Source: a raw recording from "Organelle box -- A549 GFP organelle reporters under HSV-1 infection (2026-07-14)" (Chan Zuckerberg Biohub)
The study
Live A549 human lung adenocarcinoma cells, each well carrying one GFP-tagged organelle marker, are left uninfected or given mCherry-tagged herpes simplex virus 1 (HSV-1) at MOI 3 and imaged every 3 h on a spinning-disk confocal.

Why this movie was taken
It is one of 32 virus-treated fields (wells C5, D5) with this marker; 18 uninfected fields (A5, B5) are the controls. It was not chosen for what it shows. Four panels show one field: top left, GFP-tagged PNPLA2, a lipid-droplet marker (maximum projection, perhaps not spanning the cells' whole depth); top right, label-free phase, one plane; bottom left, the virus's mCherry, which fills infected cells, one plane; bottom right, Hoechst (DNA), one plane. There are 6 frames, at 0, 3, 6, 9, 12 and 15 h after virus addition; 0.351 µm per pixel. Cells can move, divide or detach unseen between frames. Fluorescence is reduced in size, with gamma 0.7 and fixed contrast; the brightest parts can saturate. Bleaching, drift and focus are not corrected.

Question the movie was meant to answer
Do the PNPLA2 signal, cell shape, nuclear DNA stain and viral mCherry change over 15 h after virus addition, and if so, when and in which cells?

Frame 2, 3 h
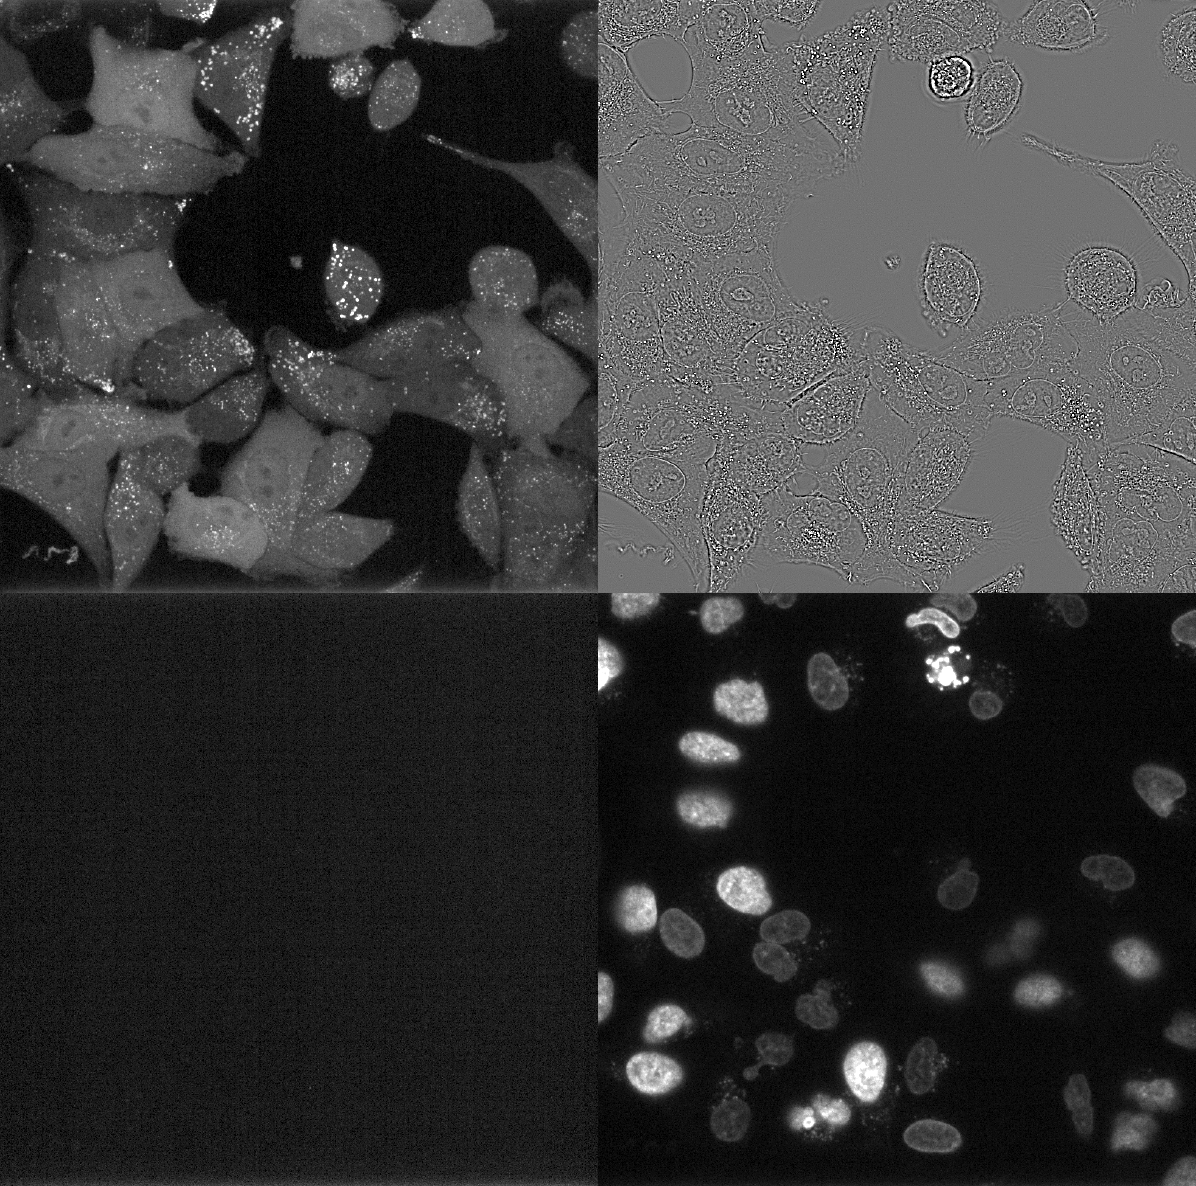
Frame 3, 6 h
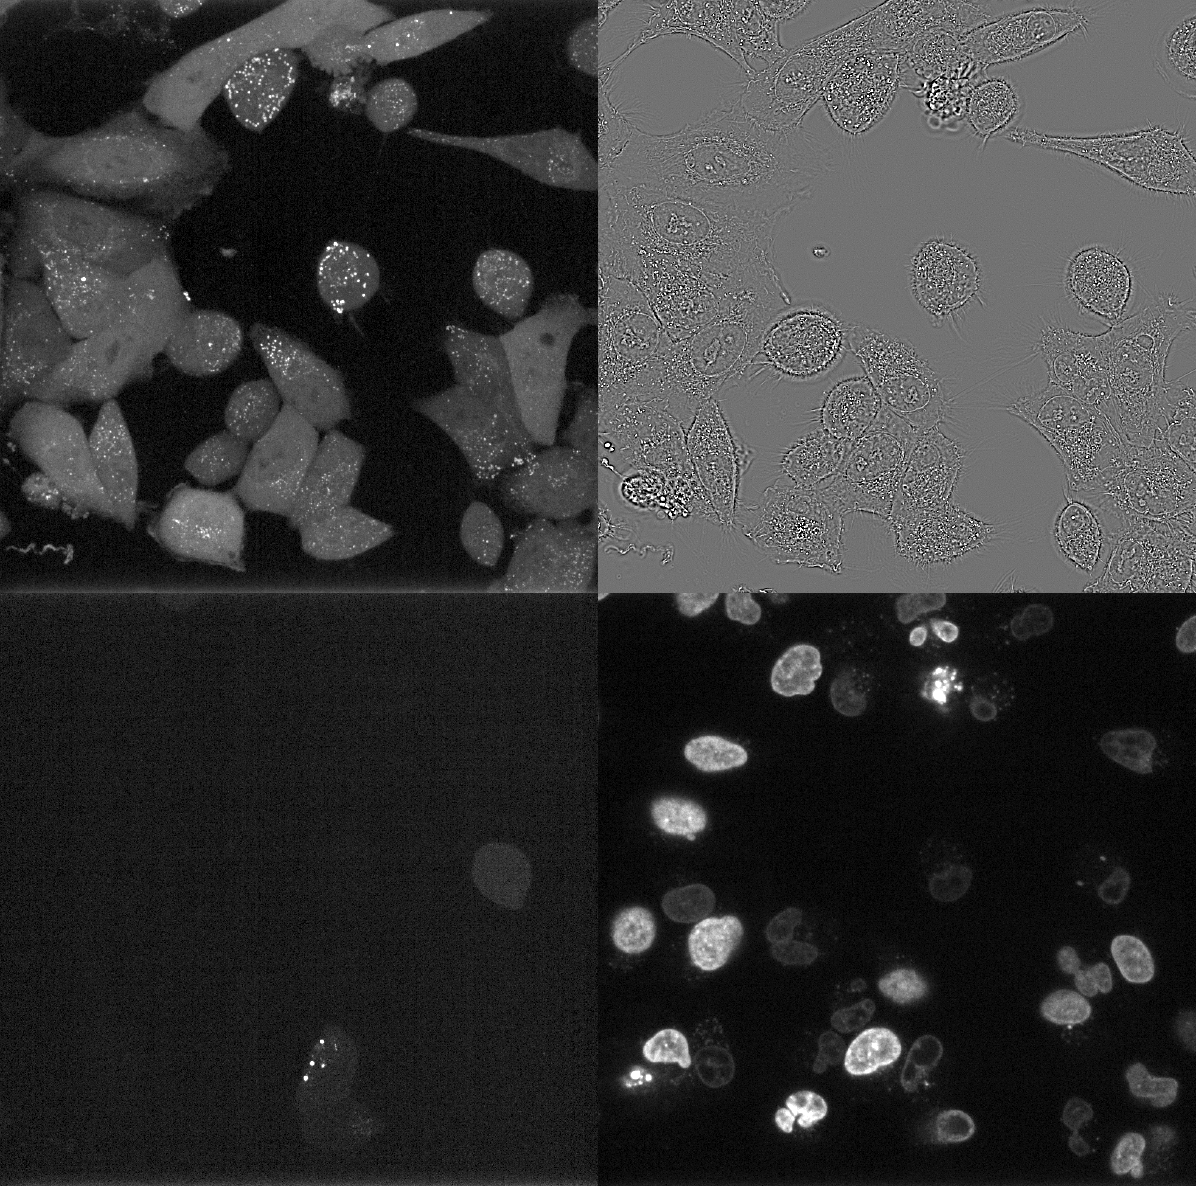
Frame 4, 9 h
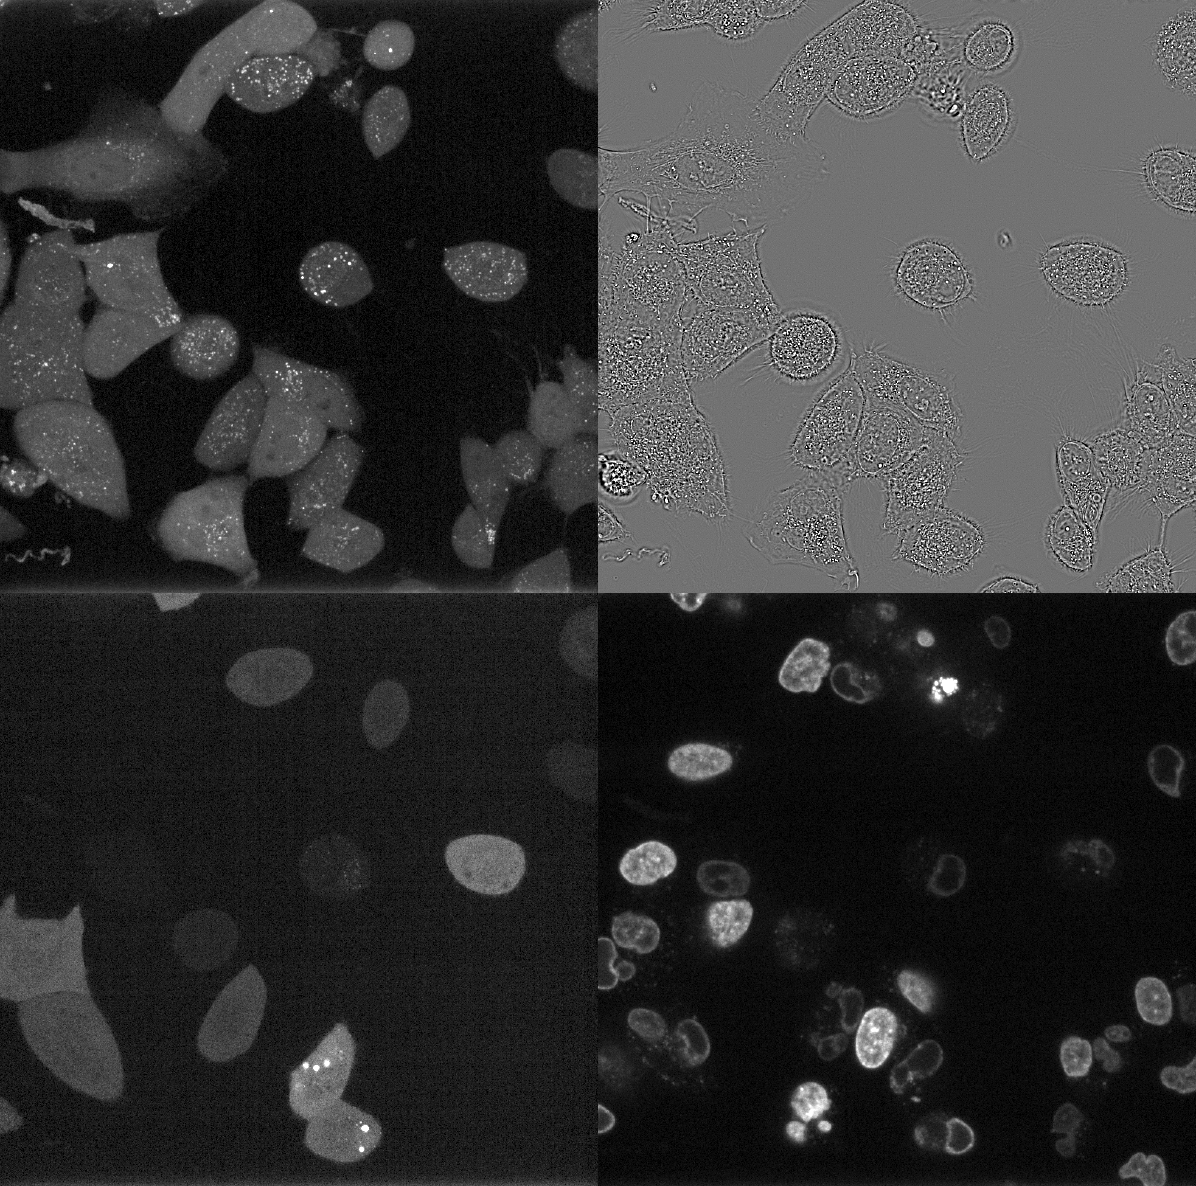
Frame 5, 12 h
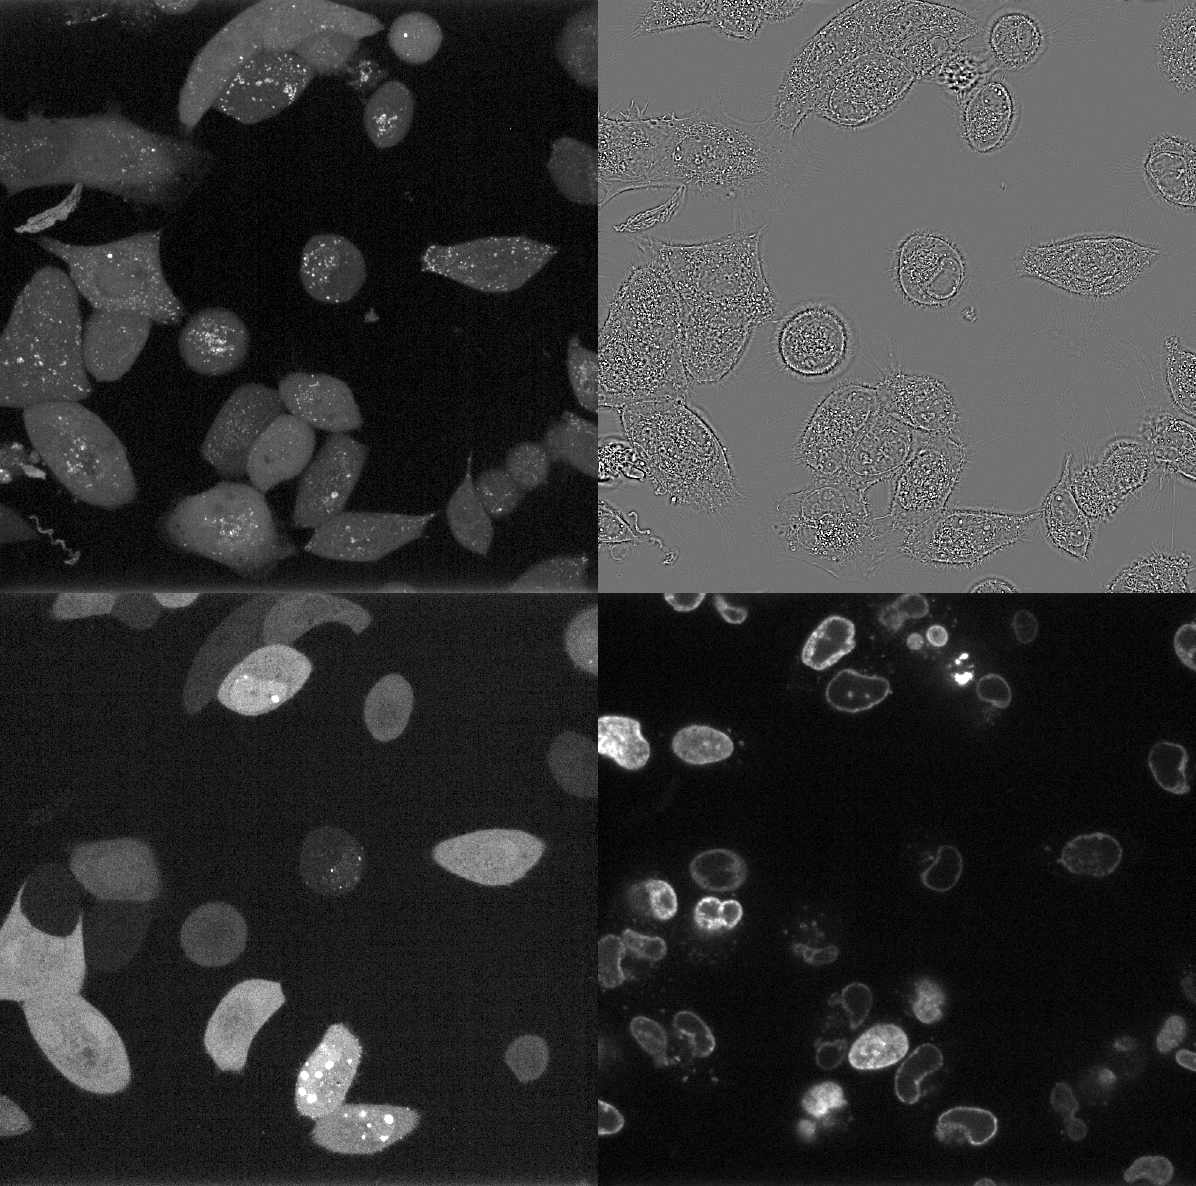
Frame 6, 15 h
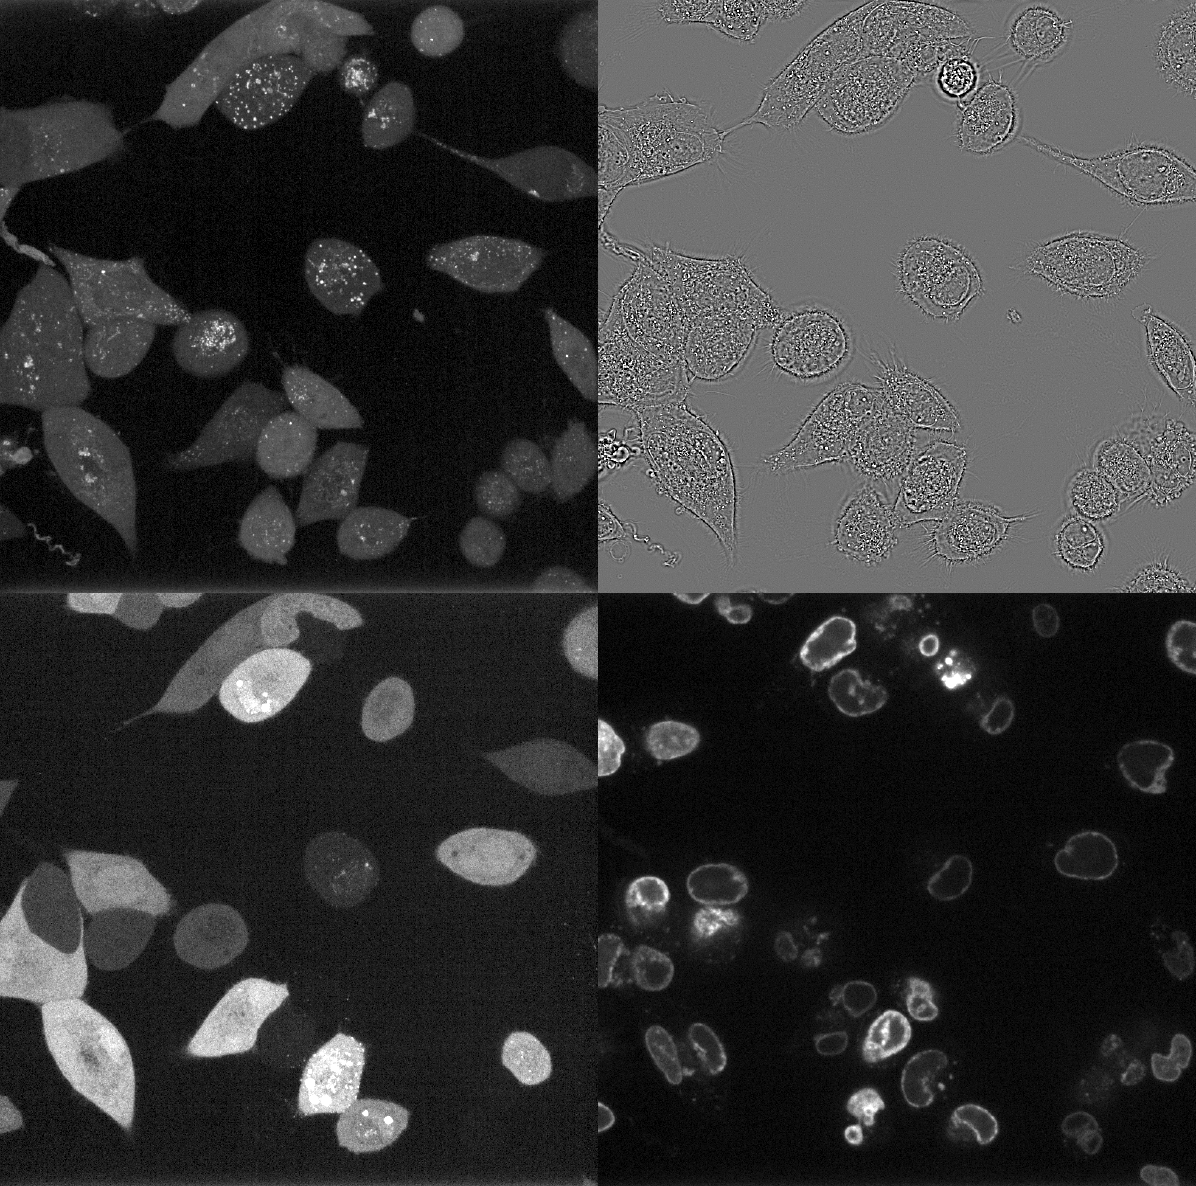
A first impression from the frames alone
Two nuclei apparently sharing one infected cytoplasm hollow out at different rates. Seen: one positive cell outline lies over two adjacent nuclei. At 9 and 12 h one nucleus is a clear Hoechst rim with a few internal strands, while its neighbour is more evenly filled; by 15 h both look more rim-like. Established: HSV-1 replication compartments grow from genomes that reach a given nucleus, and viral regulatory proteins are made in the shared cytoplasm. Inference: if this is one cell, both nuclei see the same viral proteins and host signals, so the lag would point to a nucleus-autonomous limit, such as the number of genomes delivered or local silencing. That would be a natural internal control for the cell-to-cell variation in onset. Overlapping cells or different focal heights could imitate it.

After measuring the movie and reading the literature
Fused herpes-infected cells can keep unlike nuclei
Two neighbouring lung cells appear to merge between 6 and 9 hours after herpes virus was added, and from 9 to 15 hours one of their two nuclei looks filled with DNA stain while the other looks hollow, although both sit in the same virus-positive cell; 1 other merged pair of the 5 that could be followed did the same.

The tests this claim needs most cannot be run here: DNA z-stacks, a membrane marker, and viral genomes or proteins per nucleus. Pairs were also picked by eye. What follows is what the images allow.

At 9, 12 and 15 h one smooth mCherry outline at the lower left holds two nuclei. The left stays filled (inner/rim Hoechst 0.78, 0.76, 0.77) and the right is hollow (0.28, 0.36, 0.33), with equally sharp edges. Hand-drawn ellipses give a smaller difference in the same direction. The left nucleus has not caught up by 15 h, contrary to the first reading.

At 6 h this was not a binucleate cell. Two neighbours lay side by side with a border in GFP and phase. By 9 h there was one cell with about 90% of their joint area and GFP reduced only as much as the field (x0.75 against x0.78). A 9-fold difference in nuclear Hoechst shrank to 1.25-fold. Fusion is the simplest account. Of 8 such pairs in four infected fields, 5 showed a border in the frame before. I noticed no merger in two uninfected fields, but did not trace their lineages.

So the proposed internal control starts only at fusion. Earlier, the nuclei belonged to separate cells that may have had different virus doses or start times, and the lag need not show a limit set by the nucleus. Persistence after fusion does bear on that idea, but modestly. Five of 8 pairs were unlike in some frame and 3 were alike. Of 5 pairs measured more than once, 2 kept the same order; one reversed and then became equal, which may be focus, rotation or exchange of places. At 15 h, 3 of 6 pairs differed by 0.3 or more, against 28% of random positive nuclei by another method, so the sample shows neither excess nor levelling.

Could the format create this? The GFP maximum projection could hide a border between overlapping cells, but the single-plane mCherry and phase show none. The single Hoechst slice could make a nucleus look filled; equal edge sharpness argues against that but does not exclude it. Gamma was undone, and Hoechst values here were below saturation. mCherry over the right nucleus is 8-13% higher, so sharing is close but not shown to be complete.

Chromatin marginalisation, HSV-1 fusion and variable onset between cells are known. I found no comparison of nuclei within one HSV-1 syncytium. No paper accompanies the data. A blind count over all 32 infected and 18 control fields is the natural next step.

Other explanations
(a) Focal plane: L cut away from its middle would look filled. For: one Hoechst slice; pair A reverses between 9 and 12 h, from focus, rotation or swapped positions. Against: L and R edges are equally sharp in 3 of 3 frames, and L stays filled as it changes shape. About 25%.
(b) Limit set by each nucleus (genome number, silencing) in a long-standing binucleate cell, as the reader proposed. Against: two cells at 6 h. Such a limit acting after fusion remains possible, about 35%, and overlaps with the best explanation.
(c) Two overlapping cells. Against: no internal step in the outline, GFP or phase, while true neighbours in this field show sharp mCherry edges. For: mCherry differs by 8-13% over the two nuclei. About 10%.
(d) The bright-nucleus cell left and another dim cell took its place in the 3 h gap. Against: area and GFP add up; both bright left-field nuclei lost between 6 and 9 h sat where multinucleate positive cells with dimmer nuclei then appeared. About 10%.
(e) Failed cytokinesis. Against: 9-fold different Hoechst and different GFP pattern at 6 h. Under 5%.

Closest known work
Nearest opened: PMC6832731 (passages), live HSV-1 with Hoechst; replication compartments enlarge while chromatin moves to the rim. Same: hollowing. What is left as new: comparison of two nuclei in one fused cell; not treated in the passages read.
PMC5671993 (opened, passages): onset of expression varies by more than 3 h between cells, and events in the nucleus are favoured as the main source. Same idea; differs: between cells, not between nuclei of one cell.
PMC1779275 (opened, passages): a syncytial HSV-1 strain fuses CHO-nectin-2 cells without viral protein synthesis, seen by 30-45 min. Same: early fusion. Differs: MOI 50, cell type, nuclei not compared.
PMC7948757 (opened, passages): staged reporter HSV-1; the fusion, syncytium and multinucleate search words returned nothing on fused cells.
PMC5138200 (opening only): few genomes start expression per cell. PMC8472851, PMC10892784, PMC2453120 (openings only): HSV-1 fusion and fusogenic strains.
My literature searches found no paper comparing hollowing between nuclei of one HSV-1 syncytium; older non-open literature was not reachable.

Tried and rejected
Withdrawn: that fusion precedes detectable mCherry. In pair A at 9 h mCherry is already above empty ground (0.043-0.048 against 0.037), and in the main pair at 6 h the right cell is marginal (0.041 against 0.035-0.039).
Automatic segmentation merged L and R through perinuclear puncta; hand ellipses followed, then the radial measure. In a check the ellipses for 'F low 15 h' and 'D l 12 h' are misplaced and 'E up' is loose; in a check 'F low 9 h' failed (rim 0.020) and 'F up 9 h' may be affected by its neighbour, so F at 9 h rests on a check alone. The survey drops kidney-shaped nuclei, so its counts are a subset and its ratios are not on the same scale as a check.
Pairs were chosen by eye after seeing the images, so 5 of 8 is not a rate. Not runnable here: Hoechst z-stacks, membrane marker, viral genomes or ICP4/ICP8 per nucleus, shorter intervals, fusion inhibition. Dye efflux as a reason for bright and dim Hoechst cells was searched, not tested.

